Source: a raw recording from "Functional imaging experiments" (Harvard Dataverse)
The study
Two-photon imaging of one mushroom body output neuron type per fly (MBON03, MBON04 or MBON22) in 27 tethered adult Drosophila, each recorded in five 5-minute trials. Housing differed between flies, and some were never given a second fly.

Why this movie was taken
It is epoch 1 of 5 (alone, 10 min after mounting), the control trial for one single-housed female never given a second fly (inferred from the label "iso-alone"). She is head-fixed on an air-supported ball; walking is not shown and there is no timed stimulus. MBON04 neurites express GCaMP6s and tdTomato. Three panels show one single-plane field: top, GCaMP6s (green, calcium); middle, GCaMP6s dF/F, black (0 or less) through purple and orange to pale yellow (1.5 or more), F0 being each pixel's 20th percentile, with dim pixels damped; bottom, tdTomato (magenta, calcium-insensitive). 300 frames, 1.00 s apart, 0 to 300.6 s, each the mean of 8 raw frames; 0.311 µm/pixel; orientation unknown. Aligned on tdTomato and smoothed; exposed edges are filled by reflection. Focal drift, deformation and bleaching are uncorrected, so changes shared with tdTomato may not be calcium. The authors excluded the first minute because laser onset appeared to affect fluorescence. Chosen without regard to content; may be uneventful.

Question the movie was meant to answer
Does calcium signal in MBON04 neurites change over five minutes in a fly alone, and if so when, where, and independently of tdTomato?

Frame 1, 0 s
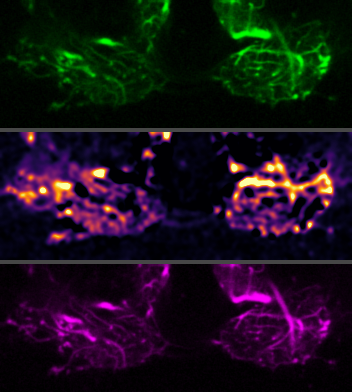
MBON04 is a mushroom body output neuron type. From other work, it is glutamatergic, sends sparse dendrites into the medial and posterior β′2 subdivisions, and projects dense axons to both hemispheres [PMC4273437]; other output neurons synapse directly onto those axons [PMC7909955]. Action potentials and synaptic input let calcium into its neurites, where GCaMP6s reports it over about a second or longer; tdTomato reports where the neurite is. This trial asks how active the cell is spontaneously, in a fly that meets no partner and receives no timed stimulus.

Branched arbors fill both hemispheres, with faint fibres crossing between them, probably a commissure. Much of this mesh may be axon, with left and right cells mixed on each side, but one plane cannot settle dendrite from axon.

Both arbors start well above their own low level for the trial, most strongly in an arched branch and its lateral extensions in one hemisphere. tdTomato in the same meshes also starts about 40–50% above its later level, nearly matching GCaMP6s. The high dF/F is therefore probably mostly a different tissue position, as the dark gaps beside hot branches also suggest, and raised calcium at laser onset cannot be read from this frame.

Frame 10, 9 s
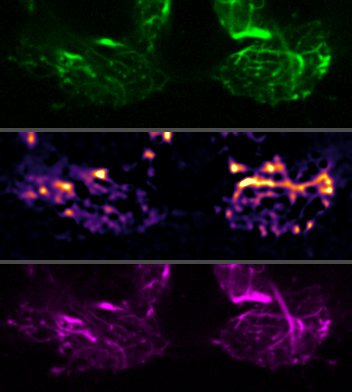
MBON04 calcium is probably falling after a brief peak at 1 s, mainly in the fine neurites of the arbor opposite the arched branch. From 1 to 9 s GCaMP6s in that mesh drops by about 26%, against 18% in the arched-branch arbor and 8% for tdTomato in both. The tdTomato pattern at 9 s closely matches that at 1 s, so part of the fading is shared bleaching or drift, but the excess is probably calcium. An outlying lateral tuft shows this most, losing over 40% in GCaMP6s but only about 13% in tdTomato.

The decline is slower than GCaMP6s usually decays after a brief event, so firing or synaptic drive is probably tapering. In two later recordings of this fly GCaMP6s also falls against tdTomato over the first nine seconds, by about 7–13%, which points to an effect of laser onset; faster bleaching of GCaMP6s would look similar, though not so uneven.

The persistent hot spots are weaker evidence: several dip at 3–4 s, as the oblique trunk lights up in dF/F and tdTomato also dips in both meshes, then return by 6 s, suggesting a brief tissue shift.

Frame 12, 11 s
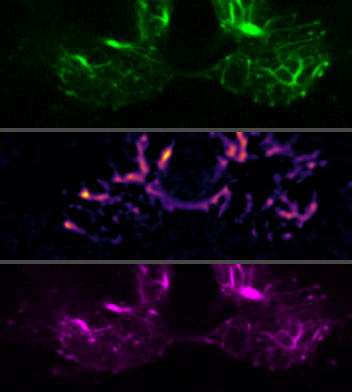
The fly's brain has probably shifted along the imaging depth, so a different slice of the MBON04 arbor is now sampled; no calcium event can be read from this interval. The tdTomato pattern reorganises within two seconds, far too fast for neurite remodelling: the oblique trunk disappears, the thick bar shrinks to an oval, a lateral tuft drops out and looping branches appear. A head-fixed fly can still move its brain through muscle contractions, perhaps of the proboscis or legs, though none is visible here.

The crossing fibres brighten in GCaMP6s dF/F as they emerge in tdTomato, so they came into focus. They join the two arbors, supporting a commissure.

At 10 s, midway through the shift, dF/F falls across both arbors and its hot spots fade, suggesting that this plane lies closer to the trial's baseline. The earlier arched-branch signal was therefore probably mostly a depth difference. The fading of the mesh before 9 s is less affected, because it happened while the tdTomato pattern was steady. The weak, diffuse dF/F left at 10 s could still include real calcium.

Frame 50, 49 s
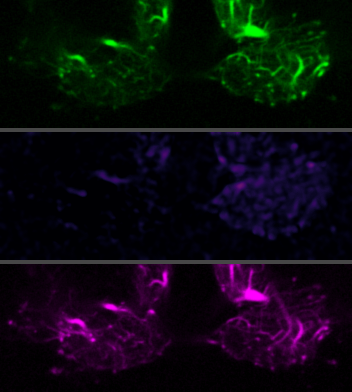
MBON04 calcium has probably risen in one hemisphere's arbor by 49 s, the strongest candidate for real activity so far. The rise is in the arched-branch arbor: between 47 and 48 s its mesh gains about 8% in GCaMP6s while its tdTomato changes by no more than 1%, and dF/F spreads weakly but almost evenly out to the branch tips. The other arbor falls slightly by 49 s and stays near baseline apart from a few thick branches. Depth movement would instead light some branches and darken their neighbours. Because the axons of both cells reach both sides, a one-sided rise may reflect local input onto the arbor rather than firing of one cell, but that is a guess, and a tilt of the tissue is not excluded.

Before this, the brain mostly rocked in depth. The pattern seen at 11 s, including the crossing fibres, weakens, returns at 24 s and 43 s, and fades between, while the oblique trunk and looping branches shift in tdTomato. This recurrence supports repeated tissue movement, perhaps muscular, rather than repeated calcium events.

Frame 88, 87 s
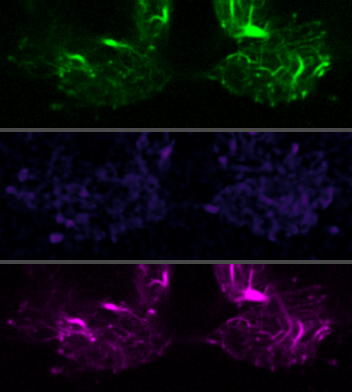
MBON04 calcium has probably risen weakly in both hemispheres by 87 s, whereas at 49 s the rise was one-sided. GCaMP6s dF/F now spreads through the fine mesh of both arbors and out to the lateral tufts, yet tdTomato looks almost as it did at 49 s. The newly raised arbor therefore changed without an obvious change of plane. Both arbors were near baseline at 62 s in a similar tdTomato view, so this is probably a fresh rise rather than one sustained since 49 s. Input or firing shared by the left and right cells could cause it, as could spread through their bilateral branches. Small shared shifts in depth remain possible.

The stronger dF/F in the crossing fibres and thick upper branches at 55, 74 and 81 s repeats the earlier depth pattern, so it is probably movement. Within that pattern, the mesh is nearly dark at 74 s but weakly raised on one side at 55 s and on the other at 81 s, hinting that the two arbors' calcium can vary separately.

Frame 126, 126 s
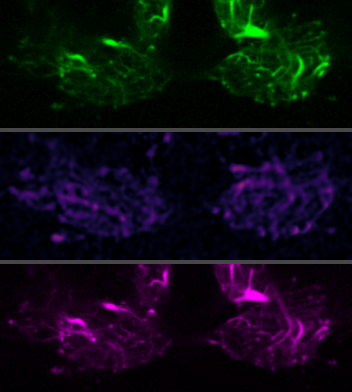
MBON04 calcium has probably risen in both hemispheres between 123 and 126 s, the clearest shared rise since the opening seconds. GCaMP6s dF/F is nearly dark in both meshes at 120–122 s. By 126 s GCaMP6s is about 15–24% brighter throughout the fine mesh of both arbors, while tdTomato gains only about 4%. Most of the step comes within a second or two, at 123–124 s, just after a brief depth excursion has lit the edge of the thick bar and the arched branch. Those spots are also hot at 101, 107, 120 and 126 s whether the mesh is dark or raised, so they probably mark a recurring depth. Common synaptic drive could raise both sides together, as could firing carried by bilateral axons.

Earlier, the rise seen at 87 s lasted until about 97 s and drained from both sides by 100 s with little change in tdTomato. From 101 to 106 s mainly the arched-branch arbor is raised, the same side as at 49 s. At 101 s tdTomato brightens there too, but at 105–106 s it does not. At 115 s the opposite arbor is the stronger one. The two sides can therefore probably vary separately, at least in part.

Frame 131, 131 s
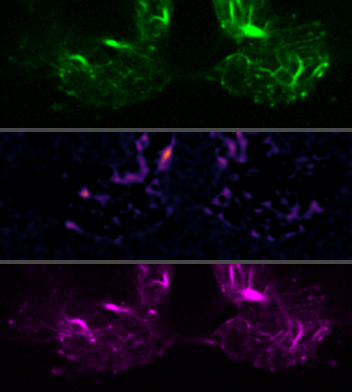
MBON04 calcium has probably fallen back toward baseline in both hemispheres, ending a rise that lasted no more than about 11 s, since the mesh was still dark at 120 s. The brain also moves in depth between 126 and 127 s: the thick bar and oblique trunk weaken in tdTomato as the crossing fibres emerge, so the first drop in GCaMP6s dF/F mixes movement with calcium.

The later fading is better evidence. From 127 to 131 s a weak, diffuse signal drains from both meshes while tdTomato changes much less, and a decline over a few seconds fits calcium clearance plus GCaMP6s decay once firing or synaptic drive stops. The crossing fibres light up in dF/F until 130 s, then nearly disappear at 131 s although tdTomato still shows them, so their calcium may be falling too, though they are faint.

The thick upper branches stay hot or intensify as the mesh darkens, repeating the earlier depth pattern, so they probably do not mark local activity. Slow residual drift could still exaggerate the decline.

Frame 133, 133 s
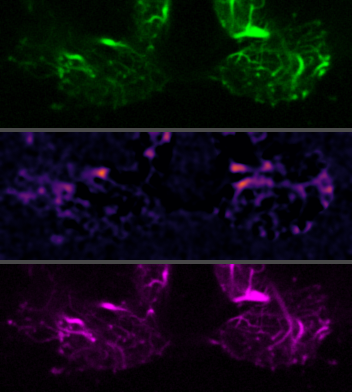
The brain has moved in depth again. MBON04 calcium probably stays low through 132 s, and nothing at 133 s clearly marks a new calcium event. By 133 s the thick bar widens and the oblique trunk strengthens in tdTomato while the crossing fibres fade. The GCaMP6s hot spots jump with them, from the upper branches to the bar's edges and the arched branch beneath it, a pattern seen at 101–126 s.

At 132 s dF/F is nearly dark across both arbors, including the upper branches that were hot at 131 s, although the neurites remain clear in tdTomato. As at 10 s, this probably combines low calcium with a plane close to baseline focus, and it supports the earlier rise having ended.

The lateral tuft opposite the arched branch, with some adjoining mesh, gains dF/F at 133 s. Its fibres brighten by about a quarter in tdTomato too, nearly as much as in GCaMP6s, so movement explains most of this and no local calcium rise is needed.

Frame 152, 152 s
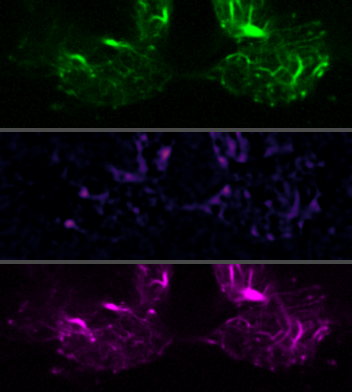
MBON04 calcium has probably risen weakly twice, at 136–137 s and again by 144–150 s, and has fallen by 152 s. From 135 to 137 s GCaMP6s brightens by about 9% in the mesh opposite the arched branch and 15% in the arched-branch arbor, while tdTomato changes by less than 2%; both are nearly dark again at 139 s. The second rise begins mixed with movement: at 140–142 s the arched-branch arbor brightens as the bar's edges become hot. By 145–149 s dF/F spreads evenly through both fine meshes with the hot spots of either depth extreme nearly absent, the opposite mesh having joined at about 144 s. Such an intermediate plane could look mildly raised everywhere, but a similar plane was dark at 132 s, which favours calcium. Shared synaptic drive, or firing carried by bilateral axons, could raise both arbors together.

Its end is less certain, because by 152 s the crossing fibres strengthen slightly and the oblique trunk weakens in tdTomato.

The lateral tuft follows the mesh: it is raised at 136 and 143–149 s and low at 139 and 152 s. At 145–149 s its GCaMP6s exceeds what tdTomato predicts, so it probably shares the calcium rise.

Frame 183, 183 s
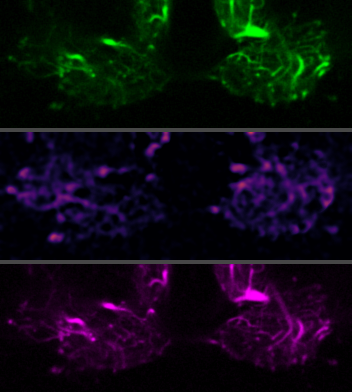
MBON04 calcium has probably risen briefly in both hemispheres around 162 s and is rising again at 183 s. At 161–162 s GCaMP6s dF/F fills both fine meshes diffusely, more strongly opposite the arched branch, then is almost gone at 167 s although the tdTomato arbor remains in a similar view. The mesh was only weakly raised at 157 s, so the main rise lasted no more than about 10 s. Common synaptic drive or firing carried by bilateral axons remains plausible, though small depth shifts are not excluded.

From about 168 to 178 s both arbors are moderately raised, as the plane drifts back and forth, and at 181–182 s the signal weakens. The rise at 183 s therefore starts afresh. It follows a return toward the depth seen at 101–126 s, with a widened thick bar and hot spots at the bar's edges and arched branch. That depth was already reached at 182 s, when both meshes were dim. Within the next second GCaMP6s gains about 8% opposite the arched branch and 12% beside it, while tdTomato barely changes, so this step is probably calcium. The lateral tuft gains in tdTomato as well, so movement contributes there.

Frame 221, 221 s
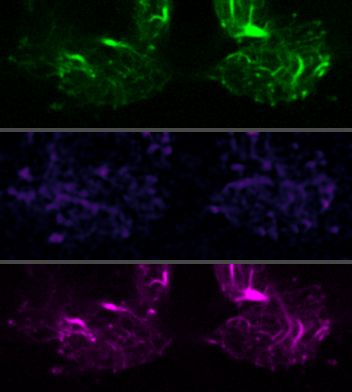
MBON04 calcium probably stays raised in both hemispheres until about 195 s, is low by 203 s, then rises and falls twice more before 221 s. GCaMP6s dF/F is high through both fine meshes for most of 184–195 s, weakens at 196 s and is nearly gone at 200–203 s, while the bar's edges and arched branch stay hot and tdTomato changes little. That near-constant-depth comparison strengthens the reading that the signal at 183 s included calcium. This rise lasted roughly 13 s, starting near 183 s.

From 203 to 207 s GCaMP6s climbs again by about 17% in both meshes, against 3% for tdTomato, and by 212 s it has lost nearly all of that gain. By 215–217 s the meshes fill once more, then dip at 218 s with no change in tdTomato, so renewed shared drive or firing carried by bilateral axons is more likely than one continuous rise. At 206 and 208 s the crossing fibres also show dF/F without the bar's hot spots, so depth contributes there. The faint, even signal left at 221 s could be residual calcium or an intermediate plane.

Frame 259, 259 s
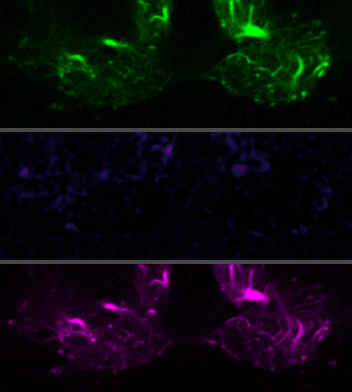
MBON04 calcium has probably risen and fallen twice in both hemispheres, around 230 s and 243 s, and is near its trial baseline by 259 s. GCaMP6s dF/F is weak at 227 s, then fills both meshes at 230–231 s; between 230 and 234 s GCaMP6s loses 12–15% while tdTomato loses about 2% with nearly the same branch pattern. At 237 s both arbors are dark. By 243–244 s a diffuse signal fills both meshes again, more strongly opposite the arched branch, and GCaMP6s drops by 8–12% by 246 s against about 2% for tdTomato. Both rises last only about 4–6 s. The crossing fibres and upper branches emerge at 242–244 s, so depth contributes to the second, but tdTomato in the mesh barely changes. Brief shared drive is a plausible cause.

The strongest local dF/F, at 250–254 s, is mainly movement: the bar's edges, arched branch and outer tips become hot beside dark gaps as the bar widens in tdTomato. Its disappearance cannot be read as the end of a calcium event. The mesh itself empties by 257–259 s. At 259 s GCaMP6s is about 15% below its level at 221 s, against 3–4% for tdTomato, so the faint signal at 221 s probably included residual calcium.

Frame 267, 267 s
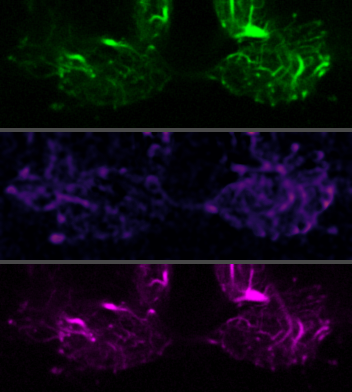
MBON04 calcium has probably risen in both hemispheres between 262 and 267 s, and two comparisons at matched depth support this. At 260 and 264 s the bar's edges and arched branch are hot, marking the same brief depth excursion, yet the mesh is dark the first time and raised the second. At 267 s GCaMP6s dF/F fills both arbors and reaches the lateral tufts, whereas at 259 s it was nearly absent with almost the same tdTomato pattern.

The rise builds over about four seconds, faintest at 263 s and starting in the arched-branch arbor, which stays the stronger side. A gradual build-up suggests sustained firing or synaptic drive rather than one brief burst. The crossing fibres also gain dF/F at 266–267 s without emerging further in tdTomato, unlike in most earlier episodes, so calcium has probably risen there too, though they are faint. That fits activity shared through bilateral branches, but common input would look the same.

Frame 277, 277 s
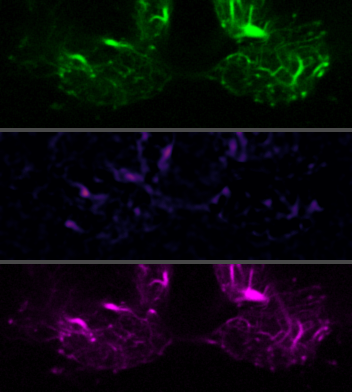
MBON04 calcium has probably fallen back to near its trial baseline in both hemispheres by 277 s, but the two arbors do not fall together. GCaMP6s dF/F drains first from the mesh opposite the arched branch, which is nearly dark by 270 s, while the arched-branch arbor stays raised. By 274 s this reverses: the arched-branch mesh has mostly emptied although the bar's edge and arched branch mark a depth close to that at 270 s, and the opposite arbor has partly recovered. Because axons of both cells probably mix on each side, separate local input to the two arbors would explain this more easily than separate firing of the cells. Tissue tilt contributes, since tdTomato also falls by about 4% in the arched-branch arbor, and is not excluded.

The brain also rocks in depth at 272 and 277 s, when the upper branches become hot. Both meshes are weakly raised at 272 s but dark at 277 s in that similar view, supporting a real final decline. The rise in the arched-branch arbor therefore lasted roughly 10 s. The crossing fibres lose dF/F by 270 s and regain it at 272 and 277 s, but then tdTomato rises with them, so this is depth. It differs from 267 s, when they brightened without tdTomato.

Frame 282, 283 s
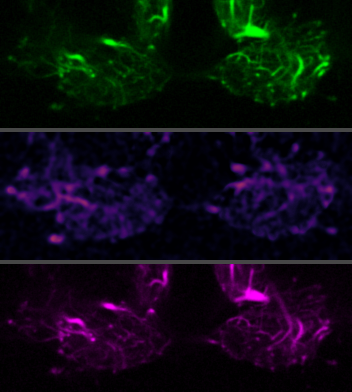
MBON04 calcium has probably risen again in both hemispheres between 279 and 281 s, after staying low through 279 s. At 279 s GCaMP6s dF/F is nearly dark in both arbors, including the upper branches hot a second earlier, repeating the near-baseline plane seen at 10 and 132 s. One second later a diffuse signal fills both fine meshes: GCaMP6s gains about 14% opposite the arched branch and 11% beside it while tdTomato is unchanged and keeps nearly the same pattern, making this one of the best-controlled onsets of the trial. It strengthens slightly by 281 s. This onset is faster than the build-up before 267 s and favours the other side, consistent with a burst of shared drive of unequal strength.

Movement adds to the signal by 283 s: the bar widens in tdTomato as the lateral tuft, arched branch and isolated tips become hot. The arched-branch mesh gains a further 4–5% in GCaMP6s without a gain in tdTomato, so it is partly catching up with the opposite mesh, which stays level. The crossing fibres stay faint in dF/F and settle nothing about calcium there.

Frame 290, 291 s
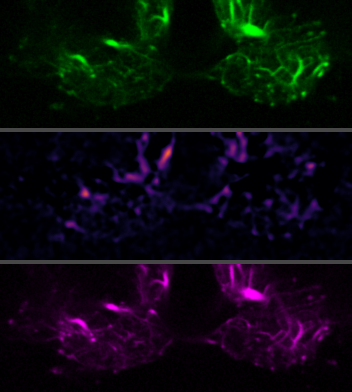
MBON04 calcium has probably fallen most of the way toward its trial baseline in both hemispheres by 291 s, so the rise that began near 280 s lasted roughly 10 s. GCaMP6s dF/F still fills both fine meshes diffusely at 286–287 s, after the tuft and arched-branch hot spots have weakened. It then drains over about four seconds, leaving roughly a third of the gain over 279 s, so the fall is not yet complete.

The brain moves in depth over the same period, so the size and exact timing of the fall are uncertain. In tdTomato the thick bar narrows to an oval, the oblique trunk fades and the crossing fibres emerge, while dF/F shifts to the upper branches and crossing fibres, repeating the pattern at 277 s. The even signal at 287 s could partly reflect an intermediate plane. The continued loss from 290 to 291 s, about 5% in both meshes when tdTomato changes little and the upper branches brighten, is better evidence that mesh calcium is falling, probably as firing or synaptic drive subsides.

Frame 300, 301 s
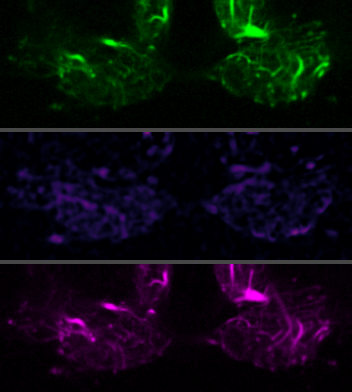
MBON04 calcium probably stays weakly raised in the arched-branch arbor while it dips and returns in the opposite one, and the trial ends before this resolves. GCaMP6s dF/F is faint on both sides at 293–295 s. By 298 s the mesh opposite the arched branch has lost 10–13% and is nearly dark, against 1–3% for tdTomato, while the arched-branch mesh hardly changes. The opposite mesh then refills diffusely by 301 s, gaining about 17% against 2% for tdTomato; the arched-branch mesh gains only about as much as tdTomato allows. The one-sided dip is consistent with partly separate local input to the two arbors, although tissue tilt could contribute.

Depth movement also contributes: the heat at the bar's edge and arched branch at 298–299 s repeats the familiar depth pattern, and the upper branches flash at 300 s and dim by 301 s.

Over the trial, this solitary fly's MBON04 probably shows weak, recurring spontaneous calcium rises, lasting about 4–13 s and mostly shared by both arbors, sometimes one-sided. The strongest local dF/F mostly reflects brain movement, so the case for calcium rests on diffuse mesh changes that tdTomato does not follow.

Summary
MBON04 carries Kenyon cell signals out of the mushroom body and sends dense axons to both hemispheres (known from other work [PMC4273437]); firing or synaptic drive raises calcium in its neurites. In this solitary fly both arbors start with high GCaMP6s dF/F that tdTomato nearly matches, so most of it is tissue position. From 1 to 9 s GCaMP6s then falls further than tdTomato. Two later recordings of this fly show a similar early fall, probably linked to laser onset. At 10–11 s the brain shifts in depth.

Afterwards the fine meshes of both arbors probably undergo weak, recurring calcium rises, most clearly at 85–97 s, 124–130 s, 136–137 s, 144–150 s, 161–166 s, 183–195 s, 206–208 s, 215–217 s, 230–231 s, 243–244 s, 263–272 s and 280–290 s. Most last about 4–13 s and reach about 10–25% in GCaMP6s. Quiet moments include 68, 100, 122, 131, 135, 167, 203, 212, 237, 259–262 and 279 s. Some rises are one-sided or staggered (49, 105–106, 268–274, 298–301 s). The brain also rocks repeatedly in depth, producing the hottest local dF/F in thick branches and, mostly, in the crossing fibres.

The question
The movie largely answers it. MBON04 calcium probably changes spontaneously, weakly and diffusely through the fine mesh of both arbors. The best evidence comes from moments with closely similar tdTomato: 62 versus 87 s, 96 versus 100 s, 182 versus 183 s, 230 versus 234 s, 259 versus 267 s and 279 versus 280 s. Between these GCaMP6s changes by about 8–27% and tdTomato by 0–3%. Over the last four minutes the two meshes' GCaMP6s follow tdTomato only loosely, and they still rise and fall together, without delay, after depth and tdTomato are allowed for. The opening signal at 0 s and the upper-branch signal throughout cannot be separated from depth. Independence from tdTomato is therefore likely for the diffuse mesh changes but not proven, because one plane cannot exclude small shifts or tilt. One alone trial also cannot show any effect of isolation.

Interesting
First, the two arbors sometimes rise or fall separately: the arched-branch arbor rises alone at 49 and 105–106 s, and the opposite mesh drains first by 270 s and dips alone at 298 s. Since axons of both cells probably mix on each side, local input may be responsible; other output neurons do synapse onto MBON04 axons [PMC7909955]. However, side-to-side differences in GCaMP6s often accompany smaller ones in tdTomato, so tilt explains part of this. Confidence is low to moderate; volumetric GCaMP6s/tdTomato ratios per side, with one-sided silencing, would test it.

Second, shared rises recur without any timed stimulus, and two later recordings of the same fly show comparable shared fluctuations. They could reflect internal state, walking, which goes with brain-wide activity in other flies [PMC10168698], or dopamine-modulated Kenyon cell drive. Confidence is moderate to high that they occur and low about the cause; ratio traces aligned to ball motion, plus simultaneous Kenyon cell or dopamine imaging, would help.

Third, the brain returns repeatedly to similar depths, and some rises follow or overlap these movements (123–124, 182–183, 264, 283 s). Muscle contraction could move the brain while motor activity drives MBON04, or movement could mimic calcium. The rocking is fairly certain, the link is not; filming proboscis and legs, with a calcium-insensitive GFP control, would separate them.

